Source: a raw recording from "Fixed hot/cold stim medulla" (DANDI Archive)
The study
The authors image live larval zebrafish by two-photon microscopy while the water flowing past them is warmed and cooled, to ask how medulla neurons represent hot and cold.

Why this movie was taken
It is one of many recordings; hindbrain planes were recorded one after another, each during its own run of the same temperature sequence. This is plane 16 of fish 72 (5 days old, nac -/-; Elavl3-H2B:GCaMP6s), aimed at the medulla; neighbouring regions may be included. The indicator sits in neuronal nuclei: each small spot is a nucleus, brighter when its neuron is active. There is one grey panel and no printed clock; 171 frames cover 0-1068 s, each averaging 15 raw frames (6.3 s), so faster changes are blurred. Pixels are 0.893 µm. Approximate temperatures: 24.5 °C at first; cooling to 19.6 (34-81 s); warming in steps to 32.8 (81-229 s); slow drift to 31.0 (to 324 s); cooling to 19.4 (to 417 s), then 18.4 (to 500 s); warming to 24.2 (to 545 s), hold, then 31.2 (628-666 s); cooling from 734 s to 18.6 (by 970 s); warming to 27.8 (980-1013 s); 25.5 at 1053 s; 28.5 at the end. Smoothed, fixed contrast, no motion or bleaching correction; speckle is noise, focus may drift, and orientation may be rotated or mirrored.

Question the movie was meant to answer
Does the activity of neurons in this plane change with water temperature, and if so, when and where?

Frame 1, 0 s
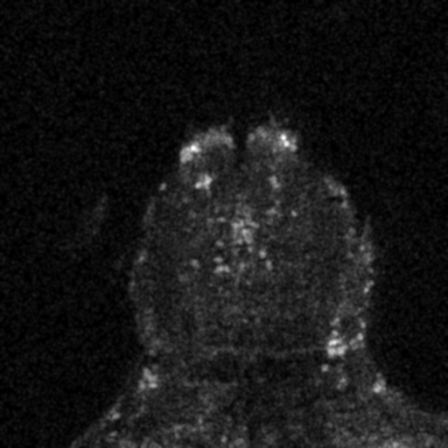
This is a living 5-day-old zebrafish brain, in which head temperature is reported by trigeminal sensory neurons whose axons enter the hindbrain. Earlier larval zebrafish work found that medulla neurons turn this input into signals for temperature level and for its rate of change, which help drive swimming. Firing lets calcium into the neuron and its nucleus, where H2B:GCaMP6s brightens and then fades over seconds, so brief spikes are lost but sustained or repeated activity shows. The repeated cooling and warming should separate cold-activated, heat-activated, change-sensitive and unresponsive cells.

At 24.5 °C, before any stimulus, the tissue shows a roughly two-sided plan: paired lobes rimmed with bright nuclei at one end, a loose cluster on the midline with a few scattered neighbours, and lateral clusters where the outline narrows. The lobed end is probably caudal, because in another plane of this fish the brain tapers at that end into what looks like spinal cord. The oval would then be hindbrain, much of it medulla, and the broad tissue beyond the narrowing probably midbrain. The lateral clusters might be cranial ganglia. The two sides do not match, perhaps because the plane is tilted. One frame cannot separate activity from indicator expression, so this is only the baseline.

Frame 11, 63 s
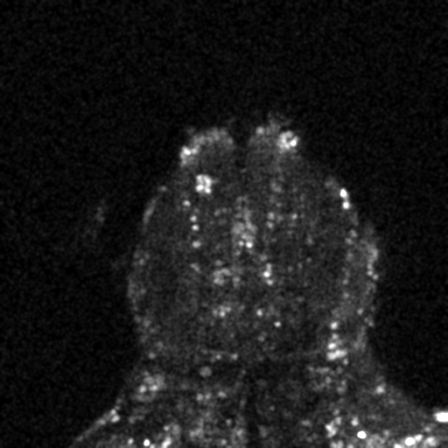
Cooling may be recruiting some neurons, but it cannot explain all the brightening so far. The compact group of nuclei below one lobe and a pair on the opposite lateral edge were already brighter at 13 s, with the water still at 24.5 °C, and more nuclei emerged across both sides before cooling began at 34 s. Such widespread early appearance probably reflects the tissue settling into a slightly different focal plane, perhaps with spontaneous or scan-onset activity.

During cooling, the lateral pair, dimmer at 31 s, brightens again by 44 s and stays bright. A longitudinal row of nuclei on one side and a few paramedian nuclei on the other strengthen through 63 s, as do cells beyond the narrowing. Sustained calcium entry driven by cold input would fit, making these candidate cold-activated cells, but continuing drift could mimic it. The midline cluster changes less. Coming warming is the test: cold-driven nuclei should fade, whereas nuclei merely brought into focus should persist.

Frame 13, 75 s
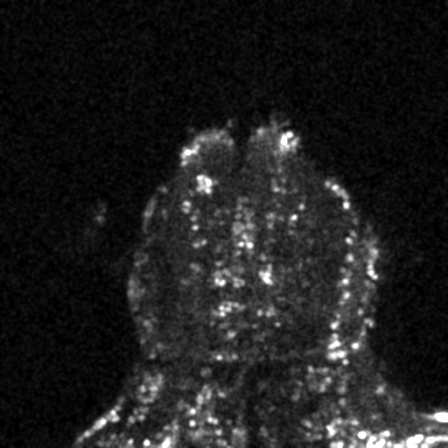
The cold is now recruiting neurons on a large scale. Between 63 and 75 s, as the water falls toward 20 °C, nuclei brighten in place: along one flank a chain of cells lights up progressively, and on both sides of the midline the paramedian groups between the midline cluster and the narrowing grow into transverse bands. Bands, chain and tissue beyond the narrowing each gain about a third to a half. Sustained cold input raising nuclear calcium fits best, because the lobes, midline cluster and transverse boundary barely change. The plane also lay close to this position at 0 s, when the water was at 24.5 °C and both bands and chain were about half as bright, so focus alone cannot explain the gain, although a small shift may add to it.

The flank chain has no equally bright partner on the other side, although bath cooling should reach both sides of the head; a tilted plane could explain this. The lateral pair now looks a weaker cold candidate than I suggested: its member nearer the lobes dims while neighbours brighten, with the water still cold. The midline cluster remains comparatively steady, apart from a pair that brightens at its rostral end.

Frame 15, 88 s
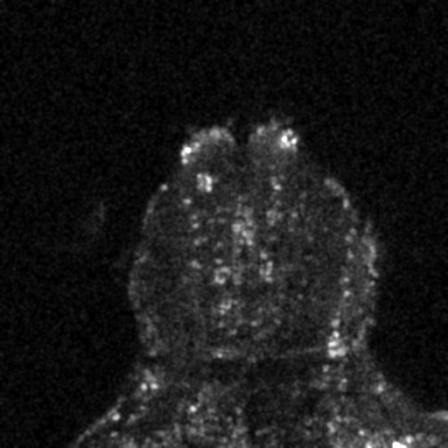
As warming begins at about 81 s, the neurons recruited by cold lose signal quickly, as expected when their drive ends and nuclear calcium clears over seconds. The flank chain, paramedian bands and tissue beyond the narrowing dim slightly by 82 s and by about a third by 88 s. The lobes, midline cluster and compact group keep their outlines over these frames, so falling calcium is the likelier main cause, although the bands look more open by 88 s and a faint transverse boundary becomes clearer, so the plane is beginning to move as well. The compact group dims too.

The test I proposed at 63 s is therefore partly met: the cold-linked nuclei fade on warming. It is not decisive, because if temperature also moves the tissue, nuclei merely brought into focus would fade too. The lobe rims and the flank chain's cluster near the narrowing stay relatively bright, but the midline cluster, which I called steady, loses its brightest rostral pair. One nucleus on the opposite caudal margin brightens, too little to identify a warming response.

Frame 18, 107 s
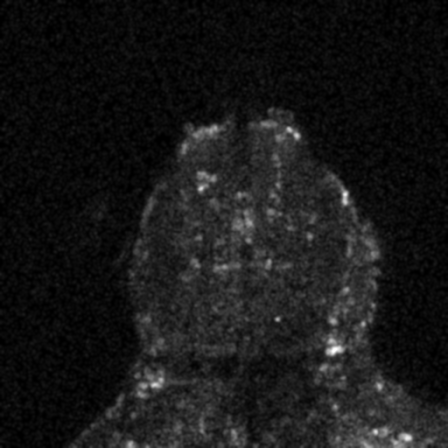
Warming continues, but the tissue is now clearly moving through the focal plane, so most of these changes probably reflect different neurons being sampled rather than a heat response. The change is gradual: between 88 and 107 s the open paramedian arrangements flatten into a thin transverse row on both sides of the midline, the rounded lobes become flatter, and a longitudinal string of nuclei emerges just rostral to one of them. Altered calcium alone would brighten or dim nuclei without reshaping the tissue.

The lobe-edge clusters and midline cluster dim, as would be expected if cold-driven firing were ending, yet they also change arrangement. A nucleus pair on the caudal margin, on the flank-chain side, brightens steadily from 94 s; warming could be activating it, or it could be entering focus. The opposite marginal nucleus I noted at 88 s has faded, so it shows no sustained warming response. The lateral cluster at the narrowing on that opposite side fills out, equally ambiguously. Repeated warming would test both.

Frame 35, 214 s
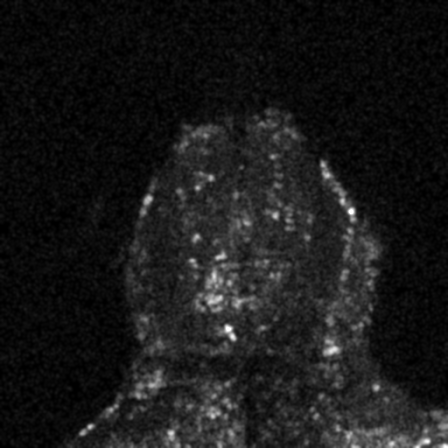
Near the temperature peak, a paramedian population lights up in what looks like a burst of firing. Between 207 and 214 s, as the water rises toward 32 °C, many nuclei rostral to the transverse row brighten together, mainly on the side opposite the flank chain, with a bright pair near the midline; signal in their region nearly doubles. Nuclei along both margins brighten as well. The row and body outline remain recognisable, so calcium entry is likelier than a new plane, although the tissue shifts slightly. In the neighbouring plane of this fish, recorded in its own run, a similar burst peaks at 220 s of the same ramp, so heat or fast warming, perhaps through an attempted swim, probably triggers it. If heat level drives it, it should last while the water stays hot.

Before this, only scattered nuclei vary. The compact group loses its arrangement by 176-188 s, after warming to 29.7 °C, and re-forms by 201-207 s after the water slips to 28.7 °C, so the plane swings with warming. One midline nucleus stays bright from 126 s; a flank nucleus is bright to 163 s and dim by 195 s. The caudal marginal pair weakens by 176 s with the water still near 29 °C, so it is a poor candidate for sustained heat coding.

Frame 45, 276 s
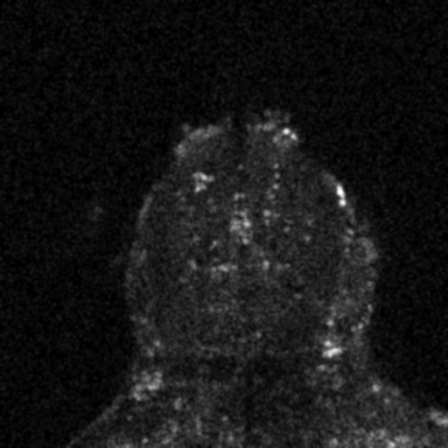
The paramedian population that lit up at 214 s falls silent within two frames: nearly half of its extra signal is gone by 220 s and almost all by 226 s, while the water stays near its hottest. Sustained heat-level coding is therefore unlikely. The nuclei dim in place and the transverse row stays visible throughout, so the fade looks like nuclear calcium clearing after a short burst rather than neurons swept out of focus. A response to fast warming, or motor-related firing during an attempted swim, would both fit.

After the temperature peak, the slow drift downward brings gradual change. From 245 to 276 s one bright midline nucleus is joined by neighbours until the midline cluster forms again, the compact group fills out beneath one lobe, and a longitudinal string appears beneath the other. Neurons released from heat inhibition could do this. However, the lobe rims strengthen and the row becomes patchier, so the plane is probably drifting back. A pair on the flank-chain margin stays bright from 245 s, a weak candidate for warmth-sustained activity that the coming cooling can test.

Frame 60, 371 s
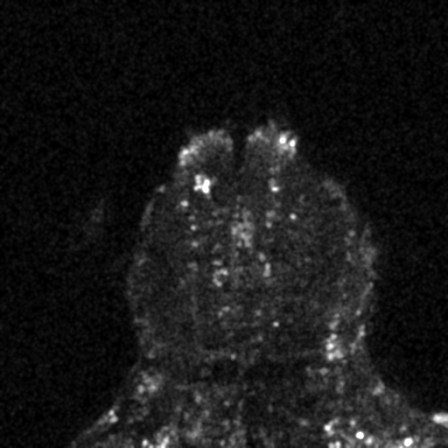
Cooling now gives the clearest candidate neural response so far. Between 308 and 327 s the compact group beneath one lobe brightens sharply while the lobes, midline cluster and transverse row hold their arrangement, so more calcium in the same nuclei is likelier than a new plane. Cooling starts at about 324 s and the water has barely cooled by then, so these neurons may respond to the temperature falling rather than to cold itself. They stay bright to 371 s as cooling continues. Their brightness at 24.5 °C at the start cautions against calling them cold-specific.

Lobe-edge nuclei on both sides also brighten from 327 s, and longitudinal strings on both sides strengthen by 339–352 s, as would be expected if cold input recruited both halves of the brain. By 371 s, however, the row has opened into rings and tissue beyond the narrowing brightens, so drift again contributes. The flank-margin pair weakens by 289 s, before cooling, which undermines my warmth-sustained reading. The cold hold should separate rate from level coding.

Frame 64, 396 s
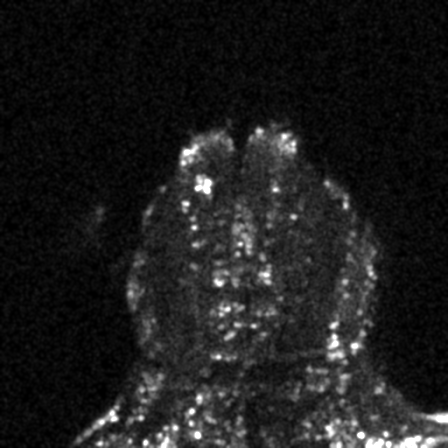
As the water cools through the mid 20s to about 22 °C, paramedian neurons on both sides, between the midline cluster and the narrowing, join in, as cold input growing with depth of cooling would produce. The increase is gradual: a few nuclei beside the midline and in the rostral bands brighten by 383 s, then whole groups strengthen by 396 s. They lie in successive transverse bands, possibly reflecting the segmental layout of the hindbrain.

The lobes, compact group and midline cluster hold their arrangement and the plane hardly moves from about 377 s, so more calcium in the same nuclei is the best explanation. These neurons were still dim at 333-352 s, when cooling was well under way and the compact group was already bright; they seem to need colder water rather than falling temperature alone. Nuclei on both body margins and beyond the narrowing brighten in the same frames, so the cold response is not confined to the bands. One flank's cluster near the narrowing and its chain strengthen too, much as in the first cooling, which ties the pattern to temperature.

The compact group stays bright, so its response outlasts cooling onset; the cold hold remains the test.

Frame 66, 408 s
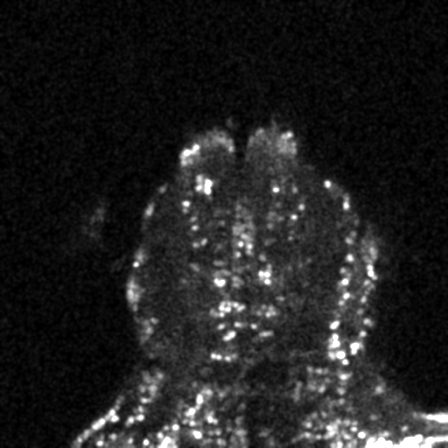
The flank chain reaches the state it showed late in the first cooling, again as the water nears about 20 °C. Its nuclei brighten over both 6 s steps, with the cluster near the narrowing already bright at 396 s and more caudal cells following by 408 s, along both an inner and an outer row. Neurons recruited at different depths of cold would produce this sequence. A tilted plane sweeping along the flank would too, but the tissue is nearly still in focus over these frames, so recruitment is likelier.

At the caudal end, nuclei on the lobe opposite the compact group blur into a diffuse patch, and part of the compact group dims while its remaining nuclei stay bright. Partial adaptation could explain the dimming, but this group also changed its arrangement late in the first cooling, so the cold hold will be a weaker test of it than I expected.

The paramedian bands brighten mostly in place, to well over twice their level before this cooling, and the midline cluster barely changes. Sharper focus could not add that much without altering the neighbouring anatomy, so sustained calcium in the bands is the better reading.

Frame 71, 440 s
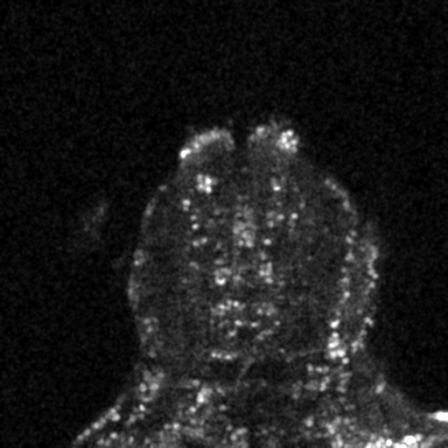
As rapid cooling gives way at about 417 s to a much slower decline, neurons driven by falling temperature should lose input while level-sensitive cold neurons keep firing. The paramedian bands fit the first pattern in part: they are brightest at about 415 s, then lose about a third of their signal through 440 s in largely the same arrangement, although the water is still getting slightly colder. Adaptation to sustained cold would look the same. In either case simple cold-level coding becomes less likely for them.

The flank chain, both body margins and tissue beyond the narrowing dim over the same period, so the decline is shared by much of the cold-recruited population. Some movement contributes: a transverse boundary and a thin oblique process sharpen beyond the bands, and the diffuse patch on one lobe resolves into a tight cluster of nuclei. But the lobes and midline cluster keep their outlines, so a new plane would not by itself explain so broad a loss.

The flank's cluster near the narrowing, the midline cluster and the compact group persist, though the compact group is dimmer and rearranged, leaving sustained cold activity possible but unproven.

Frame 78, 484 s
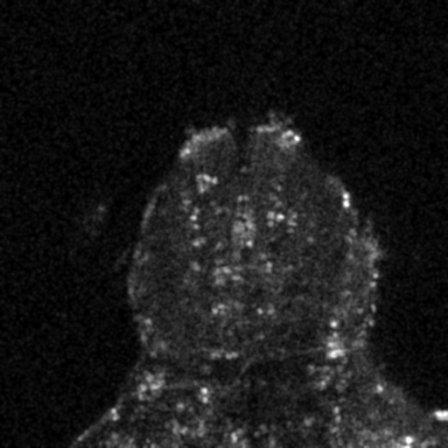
The water is now almost steady at its coldest, and most neurons that brightened during cooling keep losing signal, as expected if they adapt or follow falling temperature. The rostral paramedian bands thin to a few nuclei by 484 s, though about a third of the band nuclei are still at least twice as bright as before this cooling. The compact group dims clearly by 452 s and by 484 s is about half as bright as at 339 s, when the plane lay in nearly the same position. That argues against cold-level coding there and for sensitivity to falling temperature.

Slow drift explains part of the rest. The flank's inner row loses its distinct nuclei between 452 and 465 s, and the transverse boundary lengthens.

One group moves the other way. The small group beside the midline cluster, on the flank-chain side, was weak at the end of rapid cooling and more than doubles through the hold. Slowly building, sustained activity in cold water would do this, making it the best candidate yet for a cold-level signal. A nucleus pair on the caudal margin of that side brightens strongly by 477-484 s. It is probably the pair that brightened during warming at 94 s, so its reappearance in the cold argues against heat-specific activation and favours focus or spontaneous firing.

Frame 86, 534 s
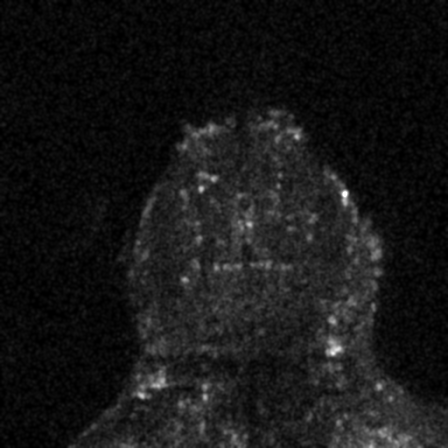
Warming from about 500 s should release cold-driven neurons, and the small group beside the midline on the flank-chain side behaves as cold-level cells would: it brightened through the hold, is still bright at 509 s, about halves by 515 s and is largely lost by 528-534 s. The midline cluster dims over the same steps. Falling calcium after cold input ends could explain both. The rostral bands lose their last excess signal by about 515 s.

However, the transverse row replaces the open paramedian groups from 509 s and is thin and continuous by 534 s, much as it was during the first warming, and the lobe rims break up by 534 s. This return of the same anatomy suggests that warming reversibly moves the tissue through the focal plane, so the group's fading is not proof of cold coding.

The compact group persists through much of the warming at about the level it had before the last cooling, and the flank's cluster near the narrowing persists too. The caudal marginal pair dims by 503-515 s, then one member brightens again, so its activity or focus fluctuates without following temperature simply.

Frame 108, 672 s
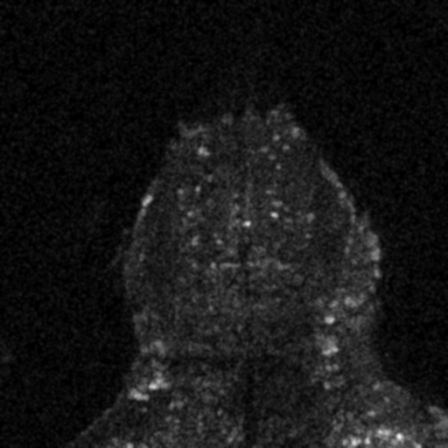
The steady water at about 25 °C shows that tissue position can change the picture without a temperature change. After warming ends at 545 s, the compact group has opened into scattered nuclei by 559-578 s. It re-forms by 603-628 s as the midline cluster fills out. By 672 s, after warming to 31 °C, both have thinned again. This suggests the tissue shifts with each warming and relaxes over roughly a minute afterwards, so the plane tracks recent temperature change rather than temperature itself.

One midline nucleus is prominent at 578 s and again at 672 s, recalling the first warming. A heat response is unlikely: in this fish's neighbouring plane a bright nucleus sits at the same spot at 24.5 °C, so warming probably just brings that neuron into view. A nucleus on the margin opposite the flank chain brightens at 666-672 s, late in the warming, as that margin did at 214 s; it is a tentative warming candidate.

The caudal marginal pair is dim at 559 s, bright by 578-603 s, strongest at 647 s and lost by 672 s. Fluctuation during the hold favours spontaneous activity or focus over temperature coding. The flank's cluster near the narrowing remains visible throughout.

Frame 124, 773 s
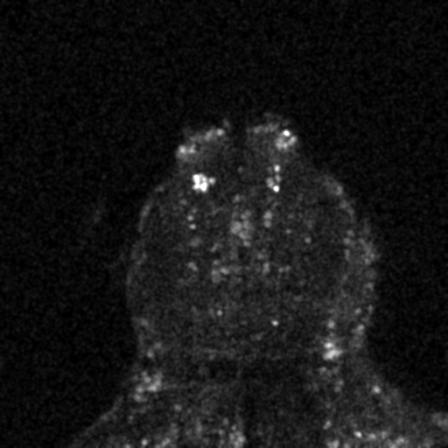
Cooling again coincides with a stronger signal in the compact group beneath one lobe, its second sharp rise at a cooling onset. At 773 s, about 40 s into this cooling, the water is probably still near 29 °C, so falling temperature, or release from heat, explains recruitment better than cold itself. On the opposite side, the longitudinal string brightens by 754 s, as do lobe-edge nuclei, consistent with bilateral drive.

The group had already re-formed by 722 s, before cooling, while the string had emerged by 691 s and the midline cluster had filled out. That repeats the slow relaxation after the previous warming, and as the group brightens its open ring fills in and the transverse row becomes patchier, so drift still contributes. But the group about doubles between 754 and 773 s while the midline cluster holds, and it is now twice as bright as late in the cold hold, when the plane was in nearly the same position. Added calcium is therefore likely.

The caudal marginal pair returns at 691 s, fluctuates, then fades by 773 s, again without following temperature simply.

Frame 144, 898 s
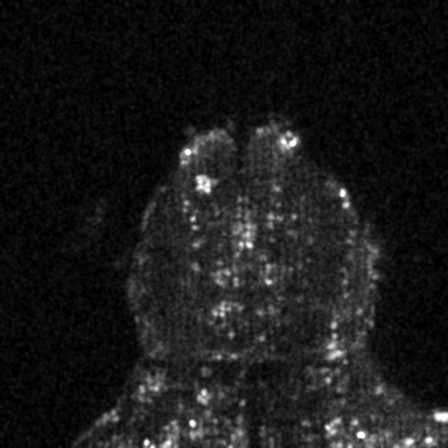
As cooling resumes and the water falls below about 22 °C, the paramedian neurons between the midline cluster and the narrowing join in again. Their bands stay weak through 880 s, then brighten on both sides by 898 s, along with the midline cluster's rostral pair. Plane position alone cannot explain this: at 797-829 s the tissue lay in much the same plane, with the water near 26 °C, and the bands were dim. They emerged in a similar temperature range during the second cooling, so their onset looks tied to temperature level, with adaptation following. Tissue beyond the narrowing brightens in the same step, as in both earlier coolings; the fine striping that appears by 880 s is an imaging artefact.

The early-responding neurons behave differently and follow the cooling rate. The water fell quickly to about 26 °C by 810 s, then only drifted to 24 °C by 873 s. The longitudinal string beneath the flank-chain-side lobe fades through this slow stretch and is largely lost by 854 s. The compact group stays bright to 836 s, dims by 854 s and recovers by 898-904 s, once rapid cooling resumes. A signal for falling temperature fits, though the plane also shifts with cooling rate.

The caudal marginal pair reappears by 892-898 s, still erratic.

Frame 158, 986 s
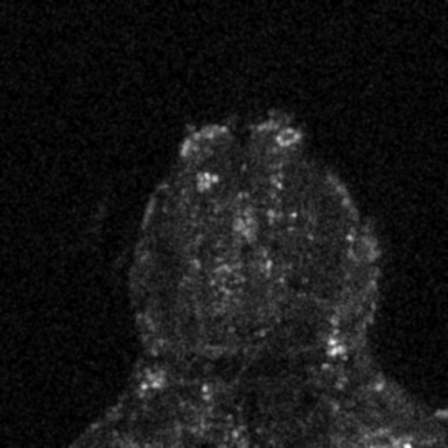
The paramedian neurons between the midline cluster and the narrowing give their third brightening in the cold, then lose signal before warming begins. Their bands peak on both sides at about 911-930 s, as rapid cooling ends with the water near 20-19 °C, dim from 942 to 955 s largely in place, and are weaker by 974 s, with the water held near 18.6 °C. This repeats the second cooling: recruitment below about 22 °C, then adaptation during the cold hold, in a plane that changes little until about 955 s. The compact group dims sooner, from about 917 s to little more than half by 948 s, as cooling stops, which suits a falling-temperature signal.

The small group beside the midline on the flank-chain side again does the opposite, brightening through the hold to 967 s and fading by 986-992 s as warming begins. This second occurrence strengthens it as a cold-level candidate.

Drift contributes late. The cluster on the flank-chain-side lobe blurs by 974 s and reforms as a ring by 986 s, while tissue beyond the narrowing dims. The flank chain holds longer, through 955 s, then is nearly lost by 986 s, just after warming starts at about 980 s; ending cold input and movement could both contribute.

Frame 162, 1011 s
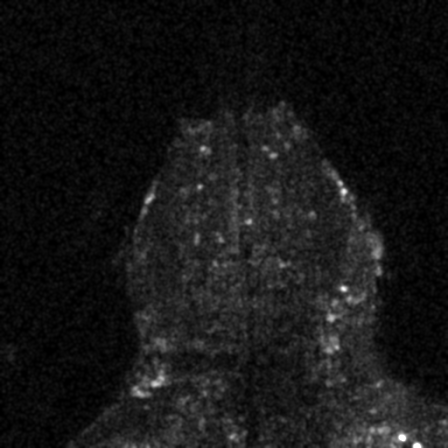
Rapid warming, to about 27 °C by 1011 s, should end cold-driven firing, but these neurons are also leaving the focal plane, as in earlier warmings. The compact group is still recognisable at 993 s, breaks into a few nuclei by 999 s, and is nearly gone by 1011 s. The midline cluster and lobe rims dissolve over the same steps. Loss of cold input could let nuclear calcium fall, but the transverse row emerges by 993-999 s, then breaks up by 1011 s as longitudinal midline lines appear and the lobes lose their outline. Calcium alone would not reshape tissue this way.

A single midline nucleus stands out from 1005 s, probably the one seen around earlier warmings, and focus is enough to explain it. Nuclei on both caudal margins brighten sharply by 999 s, then weaken somewhat despite further warming; both margins also brightened at 214 s, in another steep warming. A brief response to warming is possible, but movement could do the same. The flank's cluster near the narrowing persists while nuclei caudal to it brighten from 1005 s, so the flank chain is not simply cold-activated, unless other neurons have come into view.

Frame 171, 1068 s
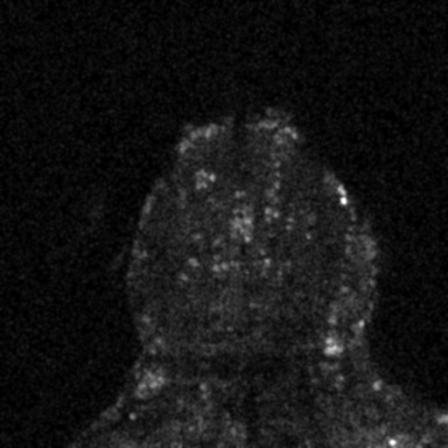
After rapid warming ends at about 1013 s, the tissue relaxes back through the focal plane, because the anatomy lost during warming returns in roughly reverse order. Little changes to 1030 s. By 1043 s the transverse row sharpens and a beaded string of nuclei emerges beneath the flank-chain-side lobe; the compact group re-forms from a few nuclei, and the midline cluster fills out by 1068 s. Mild cooling to 25.5 °C could add drive, but the midline cluster keeps filling as the water rewarms. The paramedian bands stay dim, as expected with the water well above the low 20s °C.

The single midline nucleus peaks at 1043-1049 s, during cooling and again about 30 s after warming ended, then fades into the cluster, as a cell passing through focus would. The caudal marginal pair stays erratic.

Across the run, two things change with temperature: the plane, which follows recent temperature change and relaxes in about a minute, and neuronal calcium. The best neuronal candidates are the compact group at cooling onsets, the paramedian bands and flank chain below about 22 °C, and the small group beside the midline in sustained cold. Motion-corrected single-cell traces would be needed to measure each cleanly.

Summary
In larval zebrafish, trigeminal neurons carry head temperature into the hindbrain, where earlier work found medulla neurons that signal temperature level and change. Firing raises nuclear calcium, which H2B:GCaMP6s reports over seconds. Here the compact group beneath one lobe brightened as cooling began (314-345 s and 754-773 s), dimmed when cooling slowed (854 s), recovered when it resumed (about 904 s) and faded in each long cold hold. Paramedian bands, flank chain and tissue beyond the narrowing brightened below about 22 °C in all three coolings, peaking as rapid cooling ended (75-82, about 415 and 911-930 s), then faded in continuing cold, as adapting neurons would. A small group beside the midline instead brightened through both long holds and was lost on warming. A different paramedian population, mostly on one side, lit up at 214 s, near peak warmth, and was almost dim by 226 s. Movement overlies all this: warming repeatedly dissolved the midline cluster and revealed the transverse row, and the tissue relaxed over about a minute.

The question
Yes, mainly for cold. Band nuclei became several-fold brighter in the cold, against about a fifth for the dim tissue around them, and at 797-829 s they were dim in nearly the same plane with the water near 26 °C, so neither movement nor the indicator's own temperature dependence is enough. Neighbouring planes of this fish and planes from two other larvae also brighten widely in the cold. The bands favour an adapting response below about 22 °C; the compact group favours falling temperature, though this is less secure because the plane also follows cooling rate; the group beside the midline is a tentative cold-level signal. For heat there is one brief burst at 214 s and no sustained response. The lobed end is probably caudal, which puts the bands in the hindbrain, but their exact nuclei are unidentified.

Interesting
1. The paramedian nuclei form successive transverse bands at 408 s. They could be repeated hindbrain cell groups sharing cold input; moderately likely as anatomy, and their cold recruitment is now well supported. Volumetric imaging registered to a brain atlas, with slow and fast cooling to the same temperature, would separate level, rate and adaptation.

2. The population bright at 214 s fades within about 12 s, in place. A similar burst appeared at 220 s in the neighbouring plane's own run, on the same ramp, so a link to heat or fast warming is fairly likely. It might be motor-related firing during a heat-evoked swim attempt. Simultaneous tail or motor-nerve recording would test this.

3. The caudal marginal pair fluctuates across cold, warmth and steady temperature, and is bright at 1068 s. It may be spontaneously active, perhaps as sensory cells at the surface. I am fairly confident it does not follow temperature simply, but unsure that it is firing or always the same pair. Constant-temperature volumetric recording and cell-type markers would help.

